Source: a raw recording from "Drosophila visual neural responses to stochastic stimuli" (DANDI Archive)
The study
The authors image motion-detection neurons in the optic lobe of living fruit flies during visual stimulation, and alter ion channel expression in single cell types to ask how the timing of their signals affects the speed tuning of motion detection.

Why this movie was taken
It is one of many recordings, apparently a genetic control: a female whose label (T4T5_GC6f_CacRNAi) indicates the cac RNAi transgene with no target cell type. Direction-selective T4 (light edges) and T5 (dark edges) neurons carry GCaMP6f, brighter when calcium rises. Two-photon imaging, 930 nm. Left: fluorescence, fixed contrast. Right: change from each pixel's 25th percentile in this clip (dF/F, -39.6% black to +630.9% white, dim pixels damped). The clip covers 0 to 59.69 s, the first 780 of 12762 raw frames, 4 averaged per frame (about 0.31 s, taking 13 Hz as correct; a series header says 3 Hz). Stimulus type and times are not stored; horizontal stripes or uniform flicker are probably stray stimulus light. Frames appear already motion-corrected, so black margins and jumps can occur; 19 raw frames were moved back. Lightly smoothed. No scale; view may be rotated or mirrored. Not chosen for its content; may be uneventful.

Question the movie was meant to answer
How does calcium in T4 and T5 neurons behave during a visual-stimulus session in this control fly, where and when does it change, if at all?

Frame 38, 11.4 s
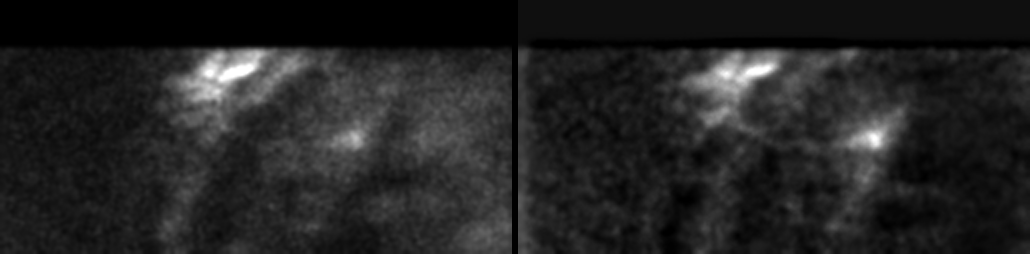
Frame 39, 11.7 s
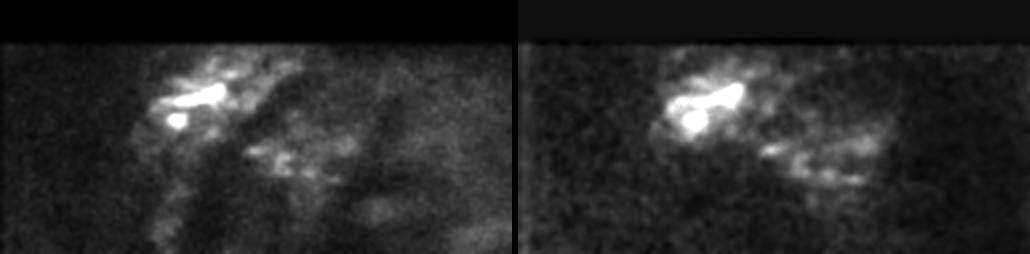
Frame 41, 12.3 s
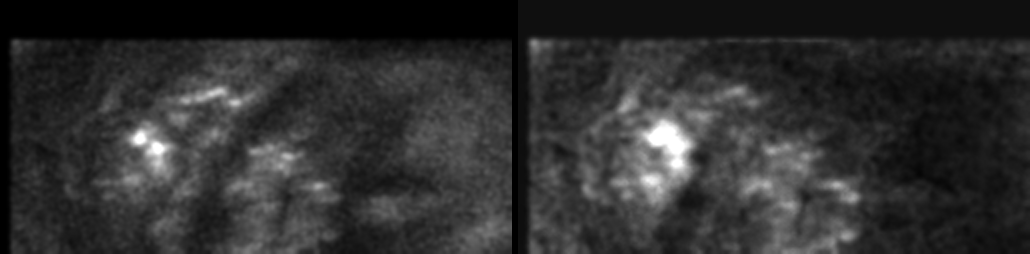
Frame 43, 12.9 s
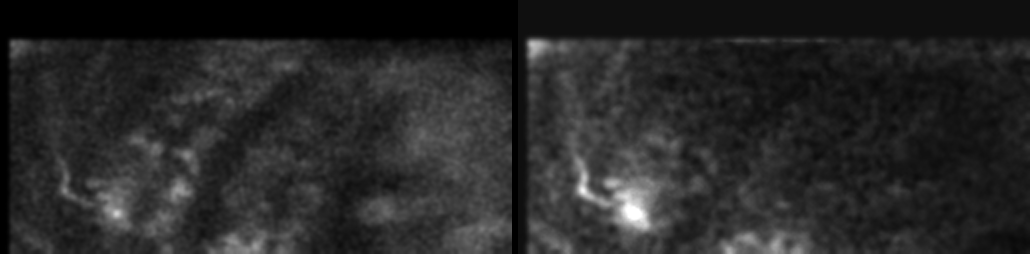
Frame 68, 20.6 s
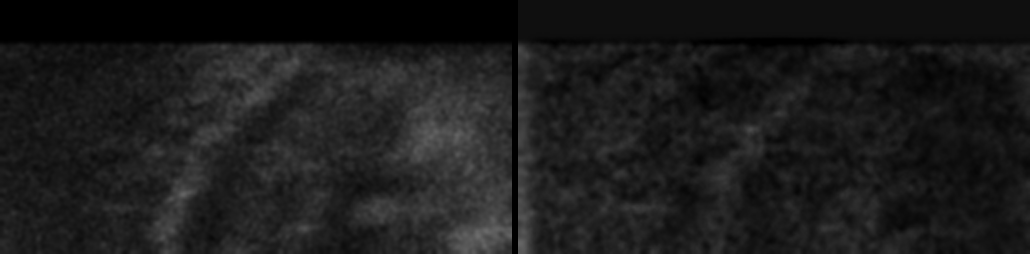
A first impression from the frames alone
Precursor activity before each brightening appears in the arbor layer that the following sweep does not mainly use. Seen: as the light starts to rise before the first and fifth bouts, the lower strip brightens about 2 to 3 s before the upper fringe. That strip dominates upward sweeps, yet the first bout runs down the fringe and the fifth starts there. Before the third bout the precursor is in the fringe, seemed to drift downward, and was followed by an upward sweep in the strip. Inference: before light edges, the layer with the opposite preference may respond first. The cause could be edge onset, a mirror reflection of the stimulus moving the other way inside the chamber, a second edge where the display wraps around, or brief release in opponent-tuned cells. T4 and T5 are known to respond little to uniform brightness, so a plain flash response is a weaker explanation. Only three cases are available, and the third is faint.

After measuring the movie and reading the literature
Fly motion cells brighten before the light edge
In 14 of 18 inferred light-edge presentations, in 5 of 6 flies, patches of motion-sensing cells brightened in the one to three seconds before the main activity wave, but they were not reliably in the opposite-direction layer, so an early response to light from the display is likelier than a new neural computation.

The tests that the original claim most needed came out against it. If the layer with the opposite preference responds first, opponent pixels should carry the larger precursor; they do so in 10 of 18 cases, which is chance. My own earlier rule, that the patch lies where the coming wave will end, holds in only 5 of 15 events when measured block by block, and I withdraw it. The cause cannot be tested without stimulus records or a masked display.

What survives is early activity linked to inferred light edges. T4 and T5 axons map visual space, and each sweep of activity is that map being crossed. Blocks of tissue brightened before the main wave in 14 of 18 light windows, spread over five of six flies, against 0 of 12 quiet windows and 1 of 10 dark-edge windows. Light and dark are inferred from background brightness rising or falling through successive sweeps. One fly, rec_15982661, showed none, and one event in rec_15982479 may simply be the front of the main wave.

In the main movie the reported events are real. The lower strip rises to 138% at 8.6 s while the upper fringe waits until about 10.8 s; the raw rise is 516 against 86 in the gap, so detector light cannot explain it. The spot returns near 57-58 s. Before bout 3, fringe activity drifts downward from 32.3 s, then the strip sweeps upward. But the same strip spot also flares at 20 and 22 s, the latter before an inferred dark edge, so these cells are not purely light-locked.

Rec_15982959 looks like the layer swap by eye, with strip patches before the downward sweep and fringe patches before the upward one. Its strip peak shifts upward only slightly, while the whole-strip centroid moves the other way. Timing within patches has the sign of counter-motion in 10 of 13 events, yet this measure is biased by the front of the main wave.

The simplest reading is that display light reaches part of the map early, through onset, overall brightening, scatter or reflection. The nearest paper I opened, PMC11025907, documents reflections and bleeding in such displays but no T4/T5 precursor in the passages read. PMC10522332 describes three surrounding screens, but use of that rig here is inference. Frame averaging cannot create leads of one and a half seconds or more.

The source paper was unavailable. The result is a caution about light-edge responses, counted in six flies and 60 s each; it is not evidence for new circuitry.

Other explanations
1) Rising brightness or static onset (about 35%). For: locked to light, both layers on average. Against: focal, moving patches.
2) Mirror-like reflection moving the other way (about 20%). For: bout 3 fringe drifts down before an upward sweep in main and rec_15982959; within-patch timing has the counter-motion sign in 10 of 13 events. Against: that sign is biased, because the first blocks reached by the main wave ramp up at the window's end; 3 of 13 have the opposite sign; layer and exit-end rules fail; in rec_15982959 bout 1 the strip peak moves only from y=198 to 182 while the whole-strip centroid moves the other way, 74 to 155.
3) Seam sliver, second edge or other scattered light (about 25%). For: appears at onset. Against: nothing decisive; geometry unread.
4) Spontaneous activity (about 10%; likelier for the 20 and 22 s spots). Against: 0 of 12 quiet windows.
5) Opponent or long-range circuit effect (about 4%). For: layer swap in the brightest patches. Against: 10 of 18.
6) Detector light, motion, processing, or leading edge of the main wave (about 6%). For: rec_15982479 bout 3 blocks are those reached first (percentile 0.10), so that event may be early main wave. Against: main-movie gap reference and leads of 1.5-2.8 s.

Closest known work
Nearest opened: PMC11025907, a display paper. Same: glossy surfaces give reflection cascades, lit walls brighten dark areas and rear-projection screens bleed light. Different: optical measurements; no early T4/T5 response in the passages read. Left as new: only the count of early, light-window-linked patches in these recordings.
PMC10522332 (opened): T4/T5 imaged at 930 nm and 6-13 Hz, three screens over 270 degrees, light/dark edges used to sort ROIs. No precursor in passages read; same rig here is inference.
PMC5582866 (opened): T4/T5 respond to local flicker and show preferred-direction enhancement and null suppression; a possible basis for onset responses, not this event.
PMC8371135 (opened): contrast-opponent T5 inputs; background only.
PMC7502748: tried, unavailable. PMC5047565: search listing only.

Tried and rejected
Opponent-layer rule: 10 of 18, rejected as a general rule. Exit-end rule, which I first judged by eye: 5 of 15, withdrawn. Counter-drift: 10 of 13 signs but a biased measure, left open. My first impression that rec_15982479 has no precursor: corrected to 2 of 3 windows, one possibly early main wave.
Processing: averaging 4 raw frames (0.31 s) and 1 px smoothing cannot make 1.5-2.8 s leads. The 25th-percentile baseline exaggerates dim pixels, but raw-unit rises remain. Motion correction could move patches slightly; shifts were mostly under 10 px. Only 60 s of each session is included, with the fifth bout cut short, so at most three light edges per fly. The main lower-strip spot touches the lower edge of the view, so its travel cannot be judged. Median subtraction removes only uniform change.

